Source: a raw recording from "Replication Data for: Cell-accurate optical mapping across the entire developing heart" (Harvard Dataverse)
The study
The deposit holds one light-sheet calcium recording of one embryonic zebrafish heart at 52/53 hours post fertilisation, reconstructed by the depositors as a 3D time series, and one still stack of its nuclei (myl7:H2A-mCherry, not shown), used to locate the cells.

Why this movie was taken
To record calcium signals across the whole heart. Heart muscle cells express myl7:GCaMP5G, brighter when calcium rises. All 207 volumes (152 planes each) are shown, one per frame. Both panels show the same field, 348 x 309 µm (0.65 µm per pixel). Left: fluorescence, a maximum projection through depth after averaging planes in groups of 4 and slight blurring, so near and far walls overlap; gamma 0.7. Right: dF/F of that projection after further blurring; black is 0 or below, white 1.15 or above. The baseline is each pixel's 10th percentile over time, so tissue at baseline is black. Contrast is fixed. The lower-right chamber is probably the atrium and the upper-left the ventricle (inferred, not labelled). Frame interval, real times, reconstruction method, plane spacing, body orientation and any stimulus or treatment, including whether contraction was suppressed, are not recorded.

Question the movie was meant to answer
Where and when does the calcium signal change across the heart during the recording?

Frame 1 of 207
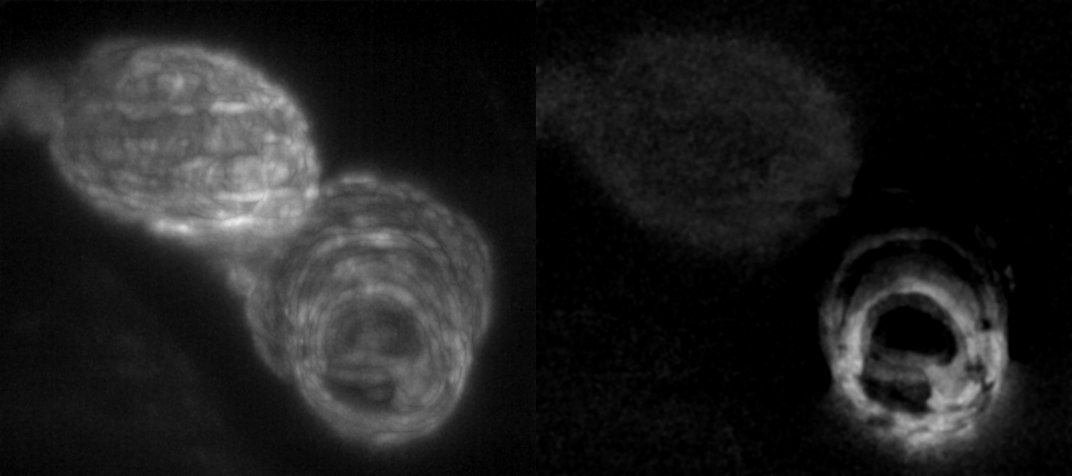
This is a two-chambered embryonic zebrafish heart, a tube of muscle cells that all express GCaMP5G, so each cell brightens when its cytosolic calcium rises. In hearts of this age, pacemaker cells at the venous inflow fire spontaneously. The action potential passes from cell to cell through gap junctions, across the atrium, slowly through the atrioventricular canal and then through the ventricle. In each cell it opens L-type calcium channels, and the calcium that enters, with some released from the sarcoplasmic reticulum, drives contraction until pumps and exchangers clear it. The recording can show the order in which regions switch on and how fast they recover.

An atrial activation has already begun. Calcium is high in a ring of muscle around the atrial pole farthest from the ventricle, probably the inflow, while the atrial wall nearer the ventricle is still at baseline. This pattern fits a wave that started at the inflow and has not yet crossed the chamber, though one frame cannot show its direction. The ventricle is evenly and only slightly above baseline, probably because calcium from a previous beat is still being cleared. The sharp-edged patches within the ring may partly reflect overlapping walls or wall movement.

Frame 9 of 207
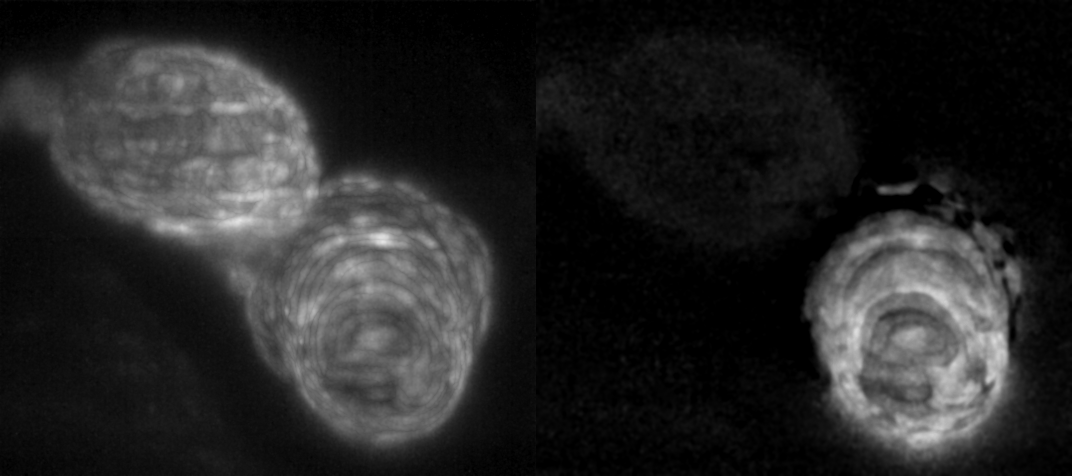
The atrial activation is spreading as a wave, which supports the reading that it began at the far, probably inflow, pole. Cell after cell toward the ventricle raises its calcium, probably as current through gap junctions brings each to threshold and opens its L-type channels. The continuous front has moved from the ring across most of the chamber, while the atrial wall nearest the ventricle is largely still at baseline. The first cells remain bright, so calcium entry and release still match or outpace removal there.

The quiet patch inside the ring also fills, its middle brightening before its upper rim; this is probably another wall seen through the projection. Isolated patches lit ahead of the front are probably deeper wall showing through, rather than separate firing sites.

The ventricle dims evenly, as expected if it is still clearing an earlier beat. The atrial outline barely changes, so wall movement now looks a weaker explanation for the sharp edges.

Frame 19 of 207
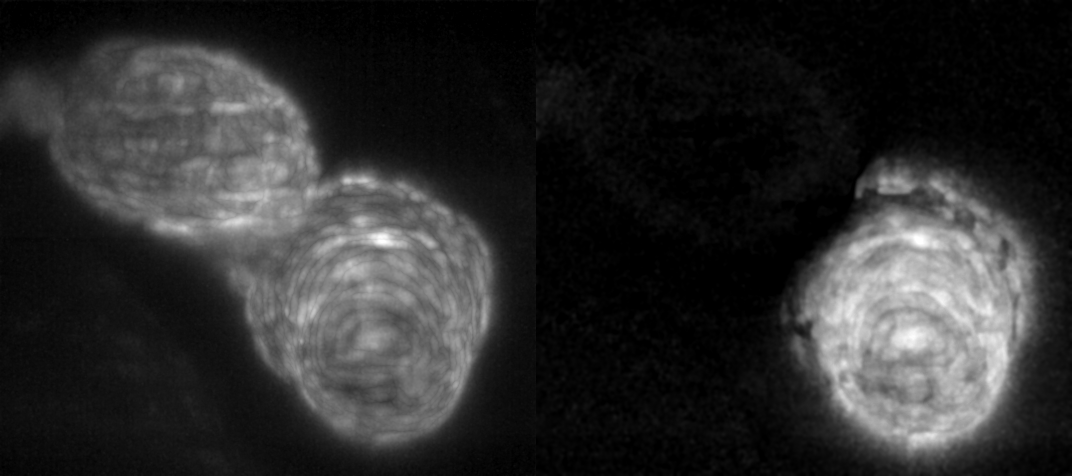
The activation has now recruited nearly the whole atrium, and calcium is still climbing in most of the muscle it has reached. The upper wall and the outer side wall fill in, and the patches that were lit ahead of the front widen and merge with it, so they belong to this same wave rather than to separate firing sites. Dark gaps persist along the upper rim and on the side toward the ventricle, so the last cells are only now being reached, or are hidden by brighter overlapping wall. The quiet central patch has almost caught up.

The earliest cells show no recovery, so each transient outlasts the wave's crossing and the atrium is calcium-loaded almost as one unit. That would normally give a coordinated squeeze, yet its outline hardly shortens, so contraction is probably suppressed or uncoupled here.

The ventricle has sunk almost to baseline, but its clearance is not finished: mid-ventricular muscle is darkest, while its rim and the probable outflow neck, at the end farthest from the atrium, still glow faintly. It shows no new rise, which fits activation not yet having passed the atrioventricular canal.

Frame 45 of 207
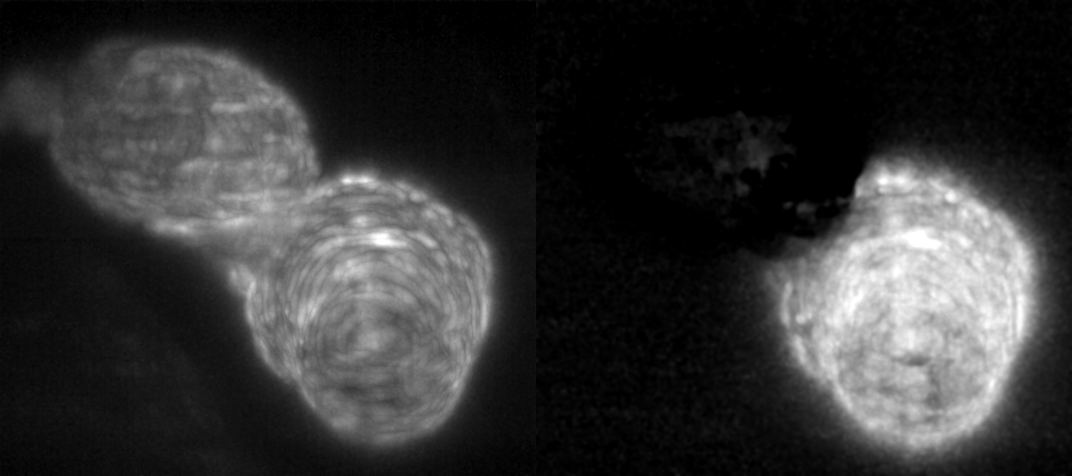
Activation has now crossed into the ventricle. The last atrial gaps, along the upper rim and outer side wall, filled first, and calcium then crept along the wall toward the canal, which is still climbing, while the main ventricular wall finished clearing to baseline. During that slow climb small patches lit at the atrioventricular junction, the one nearest the atrium first, and a larger, faint mid-ventricular patch followed the inner ones within a few frames and is still growing. This lag is the atrioventricular delay. Optical mapping of zebrafish hearts at 48 hours shows the same slowing at the canal (PMC2430899), probably set by the low-conductance connexins enriched there (PMC8558220); in a beating heart it lets the atrium empty before the ventricle squeezes.

The mid-ventricular patch looks detached from the junction, but the near-sequential lighting of the junctional patches ahead of it favours current arriving through partly hidden wall over a second pacemaker.

The atrium stays loaded, but the muscle around the inflow pole, among the first to fire, has dimmed slightly. Removal is probably starting to exceed entry there, so recovery may follow the order of activation.

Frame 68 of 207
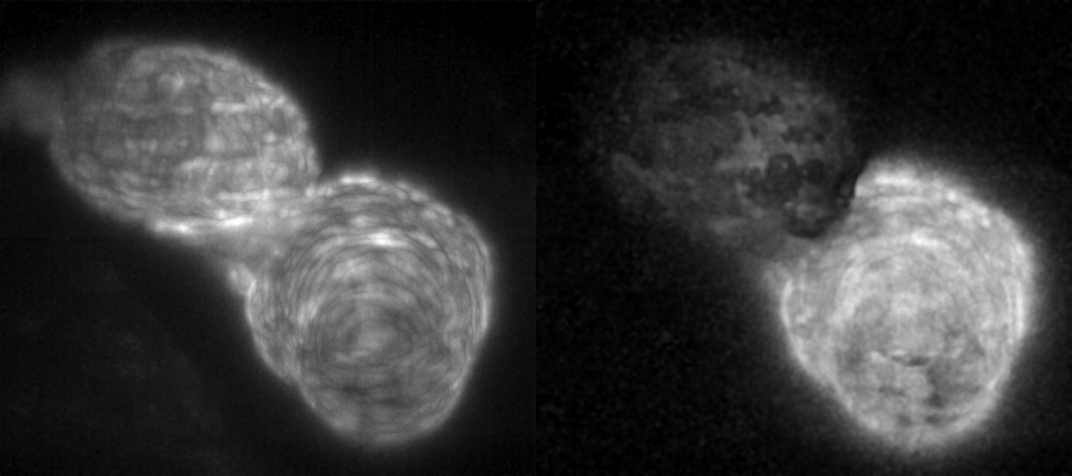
The ventricle is now activating almost throughout. The mid-ventricular patch grew outward, and nearly all of the visible chamber wall began its rise by about frame 58; since then the recruited muscle has mostly kept climbing together, still far below the atrial level. A fast spread followed by a slow rise suggests well-coupled ventricular cells that fire nearly together, then accumulate calcium gradually. The probable outflow neck, at the end farthest from the atrium, is the exception: it is still essentially at baseline. In other zebrafish hearts at 48 hours conduction also slows sharply at the outflow tract (PMC2430899).

The wall beside the canal lags. Sharp-edged, roughly cell-sized patches there fill late, and a narrow band against the atrium has risen least. The small junctional patches noted earlier therefore did not launch a front through this visible wall. Current probably entered by an overlapped or deeper wall, with the band being slow, weakly coupled canal or inner-curvature muscle.

Atrial recovery follows the order of activation: the muscle around the inflow pole has lost about a quarter of its rise, the last-reached atrial wall barely any, and the canal wall is still climbing. Neither chamber visibly shortens, even with the ventricle's calcium rising, again consistent with suppressed contraction.

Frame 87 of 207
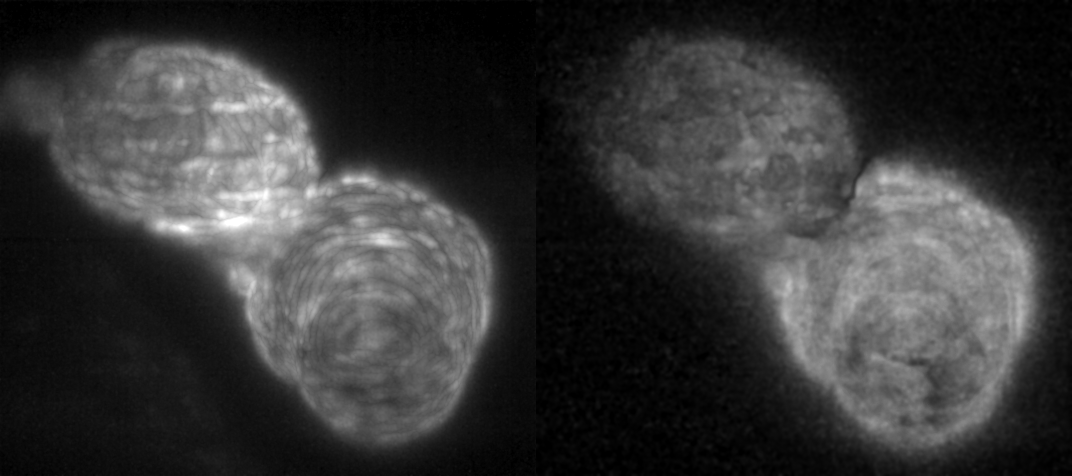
The two chambers are now in opposite phases, with the canal between them in time as well as space. Atrial muscle is clearing calcium while ventricular muscle is still loading, and the wall joining them, which began its rise after most of the atrium and before most of the ventricle, is just reaching its plateau. The atrioventricular delay therefore separates the recovery phases as well as the onsets. Within the atrium the early-firing inflow muscle stays ahead: it has lost nearly half its rise, the last-reached wall about a quarter. Similar transient durations throughout, started at different times, would do this, with calcium removed probably by sarcoplasmic reticulum pumps and sodium-calcium exchange.

The ventricular body keeps brightening gradually, while its outflow neck now begins to rise, the last region of the heart to do so. The late, cell-sized patches beside the canal rise toward their neighbours and their sharp borders soften, so these cells were delayed rather than unresponsive. The thin strip against the atrium lags but has also left baseline. The slow climb probably reflects sustained L-type entry during a long plateau, with GCaMP5G's own response lag stretching it. Both outlines stay fixed.

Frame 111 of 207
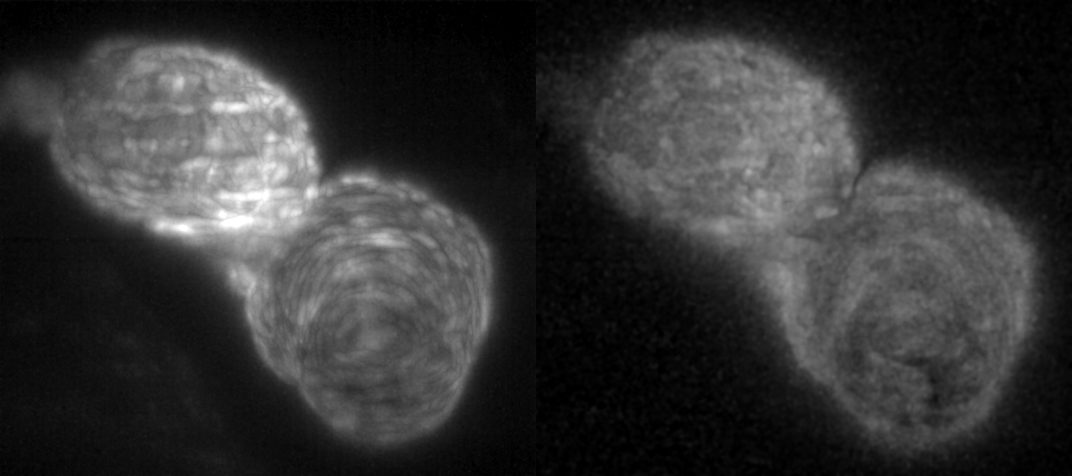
The heart passes its crossover: the atrium's average signal fell below the ventricle's at about frame 103 and is now about a fifth lower, because atrial muscle keeps clearing while ventricular muscle keeps loading. Different baselines make this a crossing of relative signals, not necessarily of calcium levels. The ventricle climbs gently and evenly, its patchwork nearly gone, as expected if sustained calcium entry still slightly exceeds removal after near-synchronous firing. The outflow neck is still well short of its peak, keeping its late start.

At the ventricular edge against the atrium, one small, roughly cell-sized patch and a sliver beside the boundary stand out, leaving only a narrow dark slit between the chambers. They are not new recruits: both began rising with the rest of the ventricular wall, around frames 50-55, and become conspicuous mainly because the atrium beside them fades.

Atrial recovery keeps the order of activation. An irregular area at the inflow pole is closest to baseline, while the wall beside the canal, reached late, stays brightest; the order remains when each region is compared with its own peak, so smaller local transients are not the main reason. Neither chamber visibly shortens.

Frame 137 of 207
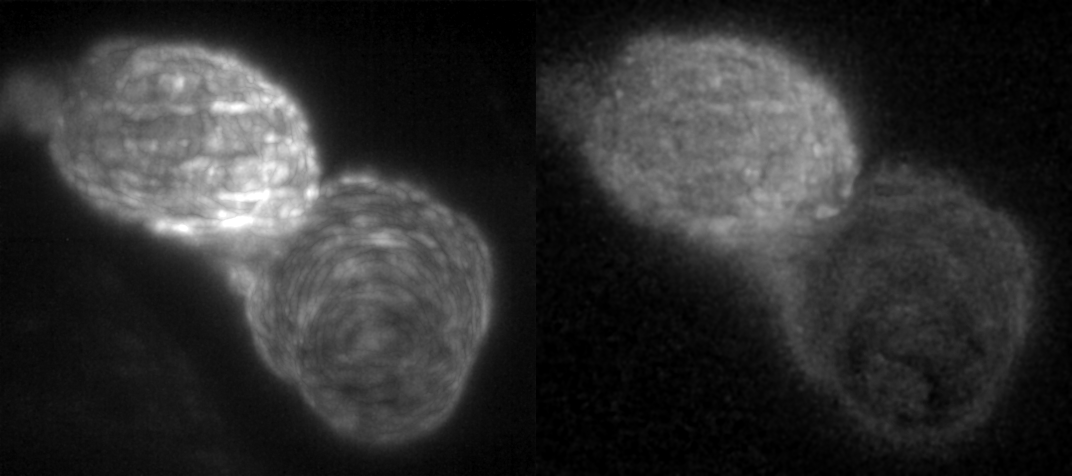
The ventricular body has reached its plateau: its calcium peaked near frame 128 and holds nearly steady and even, so entry and removal are now roughly balanced, while the atrium keeps clearing. Only the outflow neck is still rising, as expected from its late start. The ventricle is now clearly the chamber with the higher signal.

The small patch at the atrioventricular boundary stays bright as the atrium fades around it. Its signal is therefore its own calcium, not spillover from the atrium. It plateaus together with the rest of the ventricle, so it is probably ventricular muscle with a somewhat larger fluorescence change rather than late-firing canal tissue. The late ventricular wall near it matches or slightly exceeds its neighbours, as expected if cells that fired later are at an earlier stage of the same transient.

In the atrium, the irregular area at the inflow remains closest to baseline and the wall leading to the canal remains brightest. This persistent gradient is that of recovery in activation order, with each region running a transient of similar length. No new inflow activation appears, and both chambers keep their outlines.

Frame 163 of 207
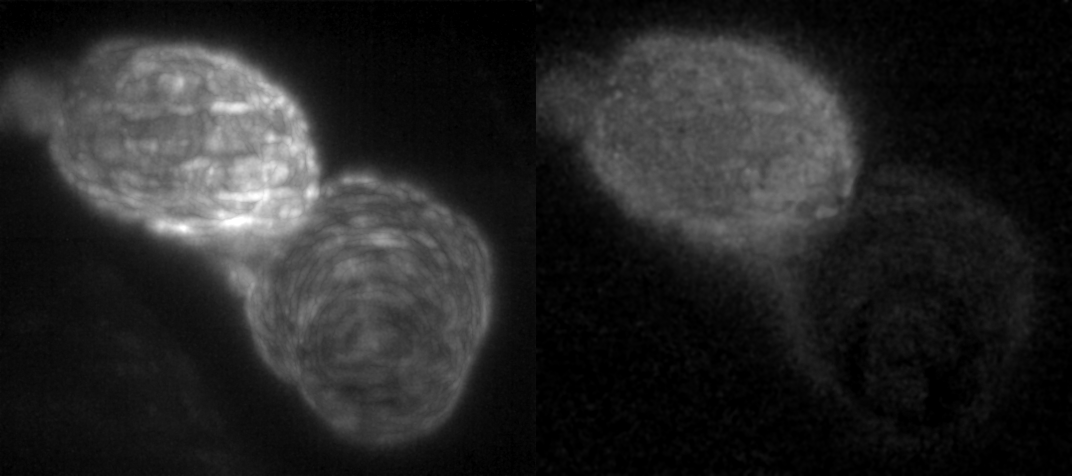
The ventricle has left its plateau and begun to recover. Its calcium has fallen by about a quarter across the chamber body, so removal now exceeds entry. The cells are probably repolarising, which closes L-type channels while sarcoplasmic reticulum pumps and sodium-calcium exchange keep clearing. No sharp recovery front crosses the body, since most of its cells fired nearly together, but recovery still follows the order of onset: the earliest-activated muscle has fallen furthest, and the outflow neck, last to activate, is only now at its peak.

The late-firing wall beside the canal stays slightly above much of the ventricle. The small boundary patch also remains brighter than its surroundings, but it has lost about the same fraction of its rise as the chamber, so it is not clearing more slowly.

The atrium is now close to baseline. The irregular area at the inflow has reached it, and the wall running to the canal retains most signal, but the contrast between them is shrinking as the whole chamber nears rest. Both chambers are therefore recovering together, the atrium well ahead. No new inflow activation appears, and neither outline changes.

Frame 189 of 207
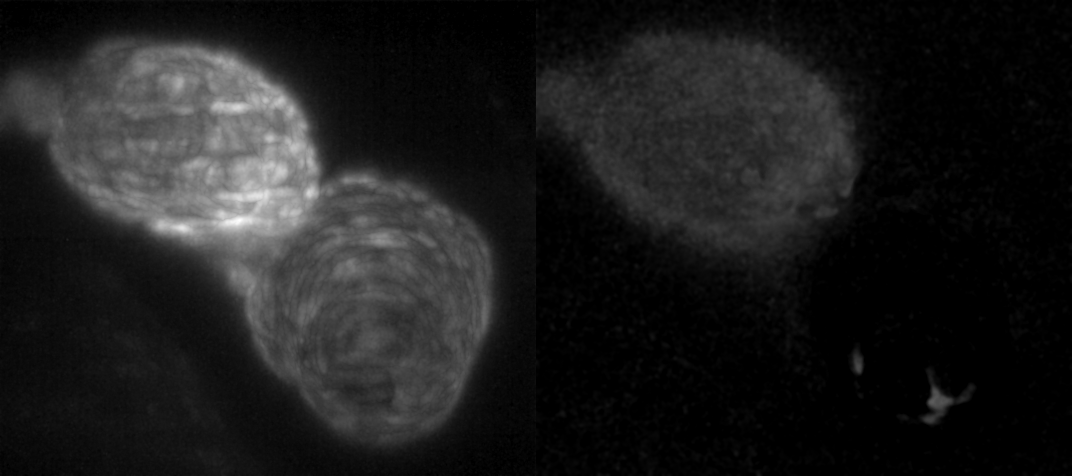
The heart is starting its next beat: pacemaker or adjoining muscle at the probable inflow pole fires while the rest of the atrium has fallen to baseline. From about frame 180 a tiny focus near the pole's far rim brightens and grows slowly into a branched, roughly few-cell patch, joined about six frames later by a second spot on the side toward the canal. The focus lies in the irregular area that cleared ahead of the rest of the atrium, so the site that recovers first also fires first, as expected if it led the previous beat too. In other zebrafish work, Isl1-positive pacemaker cells sit on both the dorsal and ventral sides of the sinoatrial junction at 2 days and form a ring there in the adult (PMC3473062), so a slow start among weakly coupled cells is plausible. The second spot could have been reached through overlapped wall or part of that ring, and need not be an independent pacemaker.

This catches the onset missing at the start of the movie and strongly supports an inflow origin.

The ventricle keeps clearing but remains above baseline; its outflow neck has started to fall only in this interval, and the boundary patch is still slightly brighter. Ventricular recovery thus overlaps the next atrial activation, supporting the earlier reading that its initial glow was left from a previous beat.

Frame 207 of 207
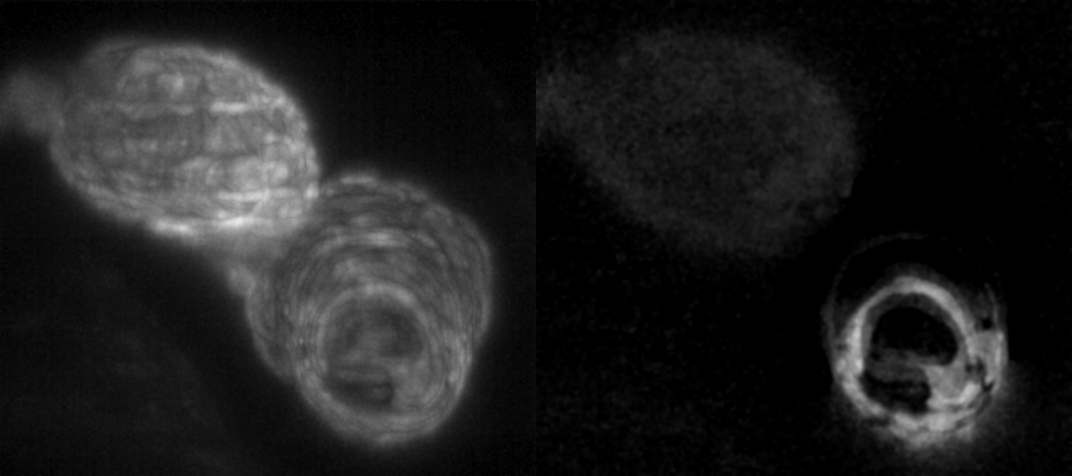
The new beat encircles the inflow and begins to leave it before the circle is complete. The outer focus and the spot on the canal side lengthen toward each other along the far rim, and a third spot appears on the opposite, outer side and joins them. The arc facing the ventricle closes last, completing a ring at about frame 200. This makes the spots more likely parts of one inflow ring than rival pacemakers, though it does not exclude several initiation sites. Conduction is probably easier around this ring than out of it, although a wall seen edge-on could also look like a ring.

The ring is not a strict first stage, however. A few frames before it closes, a thin strand already crosses its interior and a patch lights in the outer side wall. By the end that patch has grown and a faint rim appears beyond the ring, while most of the atrial wall toward the ventricle waits at baseline.

The ventricle keeps clearing to a faint glow, highest relative to its own peak in the late outflow neck, and the boundary patch has faded into it. The heart matches its starting state to within about two frames of change, so the recording spans one cycle, unless the undocumented reconstruction imposed that match. Both outlines stay fixed despite these large calcium changes.

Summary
This embryonic heart muscle works as a chain of coupled excitable cells. Inflow pacemaking, gap-junction conduction and L-type calcium entry are known from other work; GCaMP5G reports only the resulting calcium. Real times are unknown, so times here are frames.

At frame 1 an activation already rings the probable inflow pole. It sweeps the atrium, recruiting nearly all of it by frame 19. Calcium then creeps along the canal wall from about 24. The main ventricular wall clears an earlier beat by about 30-37, and after this atrioventricular delay it lights from about 33 and is almost all rising by 58; only the outflow neck waits until after 68. The chambers then run in opposite phases: the atrium peaks near 45, the canal wall near 90, the ventricle near 128 and the outflow neck near 160, and the atrial and ventricular signals cross near 103. By about 180 a new focus fires at the inflow pole, and by 207 it has closed a ring much like frame 1, less than two frames behind it. The movie thus spans about one cycle. Neither chamber visibly shortens, so contraction was probably suppressed or uncoupled, which in other zebrafish work itself slows the heart and enlarges calcium transients (PMC11118826).

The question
The movie answers this clearly for the order of regions and partly for individual cells. Calcium rises first at the inflow pole (180-207, and already under way at 1), then across the atrium (1-19), along the canal wall (24-45), through the ventricle (33-58) and last in the outflow neck (after 68). Within the ventricle, patches beside the canal lag mid-ventricle by about 20 frames. Recovery keeps the same order: atrial transients have nearly the same length everywhere, so early regions clear first. The atrium recovers from about 45 to 185; the ventricle is still recovering at 207. Projection through overlapping walls hides the exact path through the canal and some onsets. Without a frame interval, delays and conduction speeds cannot be given in real units, and different baselines limit comparison of amplitudes.

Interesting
First, the inflow fires as a near-complete ring before most of the atrium follows (180-207), and its first focus lies in the area that cleared ahead of the rest of the atrium in the beat before. This could be a pacemaker ring with a fixed leading site that conducts around itself more easily than outward, although some outer wall and a crossing strand light just before the ring closes. Confidence is moderate, because an edge-on wall could mimic a ring. Cell-by-cell activation times in the unprojected volumes, with an Isl1 pacemaker reporter, would test it.

Second, mid-ventricular muscle lights only a few frames after the junctional patches, yet well before much of the wall beside the canal (35-60). Current may enter through a preferred, hidden wall, with the lagging muscle coupled weakly. I am fairly sure of the order in this projection, but unsure of the route. Voltage imaging, tracing activation in 3D and connexin staining would help.

Third, the outflow neck rises after the rest of the ventricle has begun, peaks about 30 frames later and is slowest to clear. This matches the slowing at the outflow tract mapped in other zebrafish hearts at 48 hours (PMC2430899) and, in a beating heart, would hold outflow contraction back behind the ventricle. Confidence in the delay is high; that this region is the outflow is inferred from its position. A second delay zone resembling the canal could be tested with outflow markers and single-cell traces.

